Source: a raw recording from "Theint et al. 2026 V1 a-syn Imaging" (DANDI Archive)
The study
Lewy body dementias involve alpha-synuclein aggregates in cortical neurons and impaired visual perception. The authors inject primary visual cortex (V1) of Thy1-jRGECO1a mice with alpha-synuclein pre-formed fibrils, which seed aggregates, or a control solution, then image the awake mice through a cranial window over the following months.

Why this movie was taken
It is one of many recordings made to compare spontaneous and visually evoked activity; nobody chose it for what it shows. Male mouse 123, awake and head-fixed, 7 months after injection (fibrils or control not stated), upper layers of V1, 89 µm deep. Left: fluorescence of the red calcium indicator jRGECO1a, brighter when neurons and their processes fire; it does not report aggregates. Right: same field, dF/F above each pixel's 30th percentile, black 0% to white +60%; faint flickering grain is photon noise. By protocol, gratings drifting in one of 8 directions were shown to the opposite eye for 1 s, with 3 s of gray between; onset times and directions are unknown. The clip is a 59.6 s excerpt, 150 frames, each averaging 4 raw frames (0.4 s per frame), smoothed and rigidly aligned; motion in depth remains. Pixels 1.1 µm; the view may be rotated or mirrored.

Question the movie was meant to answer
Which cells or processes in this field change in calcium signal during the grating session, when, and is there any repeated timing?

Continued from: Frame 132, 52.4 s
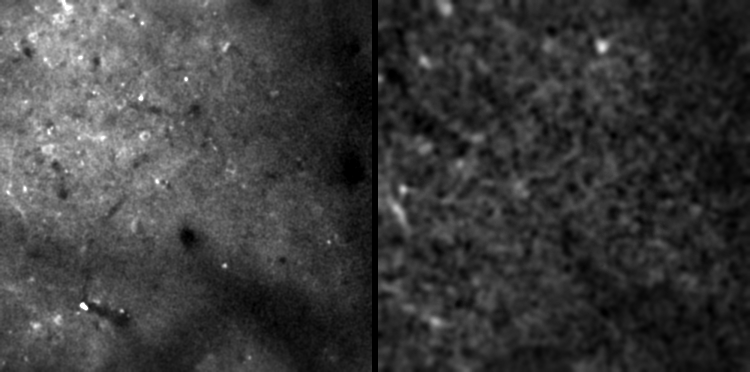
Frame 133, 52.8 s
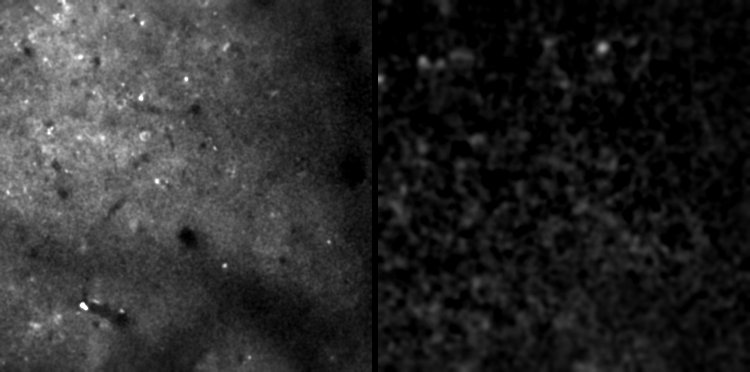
The upper-layer network loses its shared signal within 0.4 s, leaving a few compact sites active. The neuropil drops to or below baseline across most of the upper field but stays faintly raised lower down, and the long, winding process that stood out at 52.4 s, probably a dendrite or axon, is lost with it. Common input has probably stopped. The fall looks abrupt, but this indicator can lose half its signal in under 0.2 s (PMC6181368, in anaesthetised mice), so calcium clearance and unbinding can account for it. A small depth shift may have added to the preceding rise, since the bright puncta looked unusual at 52.4 s, and its reversal would add to the drop.

The compact upper-field site weakens but remains well above its quiet surroundings, and its raw outline is still visible. Because clearance alone should have removed most of the signal in one frame, the cell or dendrite is probably still firing weakly. Another site across the upper field also persists, now with a small neighbour and a faint arc that may be a soma's rim. The elongated edge process has gone, so its signal was brief or left the plane.

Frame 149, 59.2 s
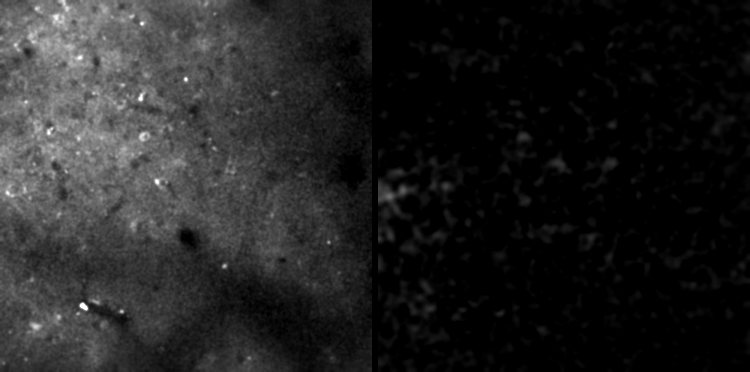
The upper-layer network sinks into another deep lull, then several cells fire before a weak, local recovery. Neuropil is below baseline almost everywhere from 54.8 to 56.0 s, as expected if shared input pauses, though slightly reduced light collection could contribute at 54.8 s. One compact corner site exceeds that fall at 54.8 s.

Separate bodies then fire one after another. A ring-shaped soma near the upper corner brightens from 56.4 s, peaks at 56.8 s and is back to rest by 58.0 s; its outline is visible while quiet at 54.8 s and again at 58.0 s, so a spike burst explains it better than refocusing. A triangular soma in mid-field, active earlier near 16.4 and 44.8 s, also fires from 56.4 to 57.2 s, leaving a faint outline at 59.2 s. An edge body with a process peaks at 57.2 to 57.6 s and fades more slowly as neuropil rises only on its side of the field, suggesting local rather than field-wide input.

By 59.2 s activity is sparse again. Taken over the clip so far, the neuropil tends to be raised in the same part of successive 4 s periods, most clearly in the run of peaks near 25, 29.6, 33.6, 37.6 and 41.6 s and again at 49.6 s. Visual input at the grating interval is the likely cause, with irregular shared episodes superimposed.

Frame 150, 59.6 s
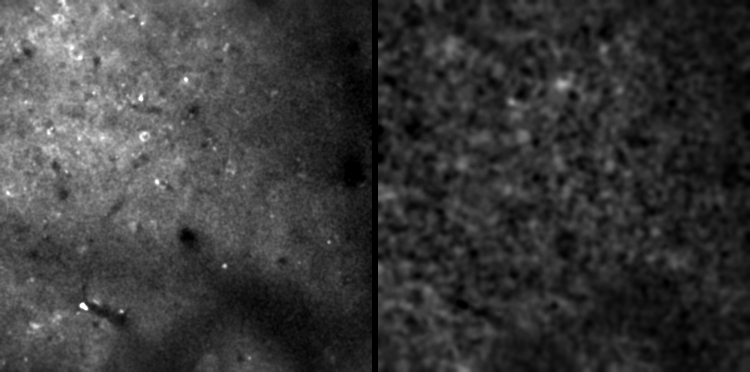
The upper-layer network ends the clip in another broad rise, one of the largest single steps of the minute. Neuropil goes from below baseline to about 9% above it almost everywhere within 0.4 s, as expected if shared visual or arousal-related input reaches many dendrites and axons together. A shift of the brain may add to it, because one ring-shaped soma sharpens near the upper corner while another at the field's edge loses its outline.

Strong somatic firing is not evident. The two brightest sites lie beside persistent bright puncta, each with a dark patch next to it, so displaced or refocused puncta explain them better than spikes. The ring-shaped soma below them, faintly raised at 59.2 s, stays raised, but its rim is also clearer, so weak firing remains uncertain. The triangular soma no longer stands out.

The clip stops before this rise can be followed. It falls outside the part of the 4 s period in which the neuropil was usually high, so arousal, movement or spontaneous input may explain it better than a grating.

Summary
Shallow V1 neurons receive shared visual, arousal-related and local input through their dendrites. Spikes and strong dendritic depolarisation admit calcium, which brightens jRGECO1a; clearance then dims it, by half in about 0.11 to 0.18 s in anaesthetised Thy1-jRGECO1a mice (PMC6181368). Here, dense neuropil surrounds a few probable somata, and activity took two forms.

First, neuropil rose broadly for about 1 s or less. The largest rises came at about 1.2, 10.8, 16.8, 18.4, 20.4, 22.0, 25.2, 52.4 and 59.6 s, with smaller ones between. The dark vessels and bright puncta did not change consistently with these rises and falls, so shared input explains most of them; a shift in depth may add in single frames such as 52.4 s.

Second, scattered cells fired briefly. One soma or thick dendrite with an oblique process responded strongly five times, at 1.2–1.6, 4.8, 12.0, 16.4–16.8 and 51.6 s, and more weakly at 36.8 s. One ring-shaped soma fired at 20.8, 26.8–27.2, 31.6–32.0 and 33.2 s, a triangular soma near 16.4, 44.8 and 56.4–57.2 s, another body from 23.2 to 25.6 s, and others once. Deep lulls near 32.4, 35.2, 48.4 and 55 s separated some of this activity. Neuropil rises were on average larger in the first half of the clip.

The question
Compact somata or dendritic nodes, some processes and the neuropil changed signal, at the times above.

There is repeated timing, though it is weak and irregular. The strongest period of the neuropil between 2.5 and 8 s was 4.0 s, the grating interval. Counting 4 s periods from the clip's start, the neuropil averaged about 2.6% higher at 0.8–2.4 s than in the rest of the period, in 12 of 15 periods; shifting the periods at random matched this in about 0.4% of trials. Peaks at 25.2, 29.6, 33.6, 37.6, 41.6–42.0 and 49.6 s show it best. Onsets of local signals clustered too, slightly earlier (86 of 132 in one half of the period). Four grating recordings from three mice, this one included, all had a rhythm near 4 s in overall brightness, and two dark-screen recordings, one from this mouse at 5 months, did not. Visual drive is therefore the likely cause, but onset times and directions are unknown, so no single response can be assigned to a grating. Rises 1.6 to 2 s apart, as at 18.4, 20.4 and 22.0 s, show other input superimposed. Movement or arousal timed by the stimuli could contribute. Stray screen light is unlikely to explain it all, since the rhythm is larger in absolute terms in brighter tissue and different parts of the field peak at different moments. Treatment is unstated, so nothing here bears on alpha-synuclein.

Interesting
1. Shared neuropil activity and strong somatic signals often separate: neuropil rises by 9 to 10% at 22.0 and 59.6 s with little somatic firing, whereas the 12.0 s response is isolated. Broad input may stay below spike threshold in these cells; in layer 2/3 of V1, neuropil answers gratings more reliably than single cells do (PMC5519560). Confidence is moderate. Grating times, a calcium-insensitive second label, and pupil and running records would test this.

2. At 23.2–24.8 s, a process loses signal while its attached body stays about 40% above rest for more than 1 s. Given the fast indicator, the body probably keeps firing; faster clearance in the dendrite may add. Confidence is moderate that the time courses differ, low to moderate about the cause. Faster imaging with simultaneous electrophysiology could separate these.

3. The soma or dendrite with the oblique process responds strongly five times but skips most 4 s periods, as expected of a cell tuned to some of eight directions. Confidence is low, because the directions are unknown. Aligning its responses to the stimulus log would test it directly.

4. Bright puncta persist throughout, two beside the large vessel segment. They could be indicator stored in lysosomes, reported in these mouse lines (PMC6181368), lipofuscin or cells associated with the vessel. Confidence is high that they persist, low about their identity. Emission spectra, unlabelled littermates, and post-mortem LAMP1 and cell-type staining would help.

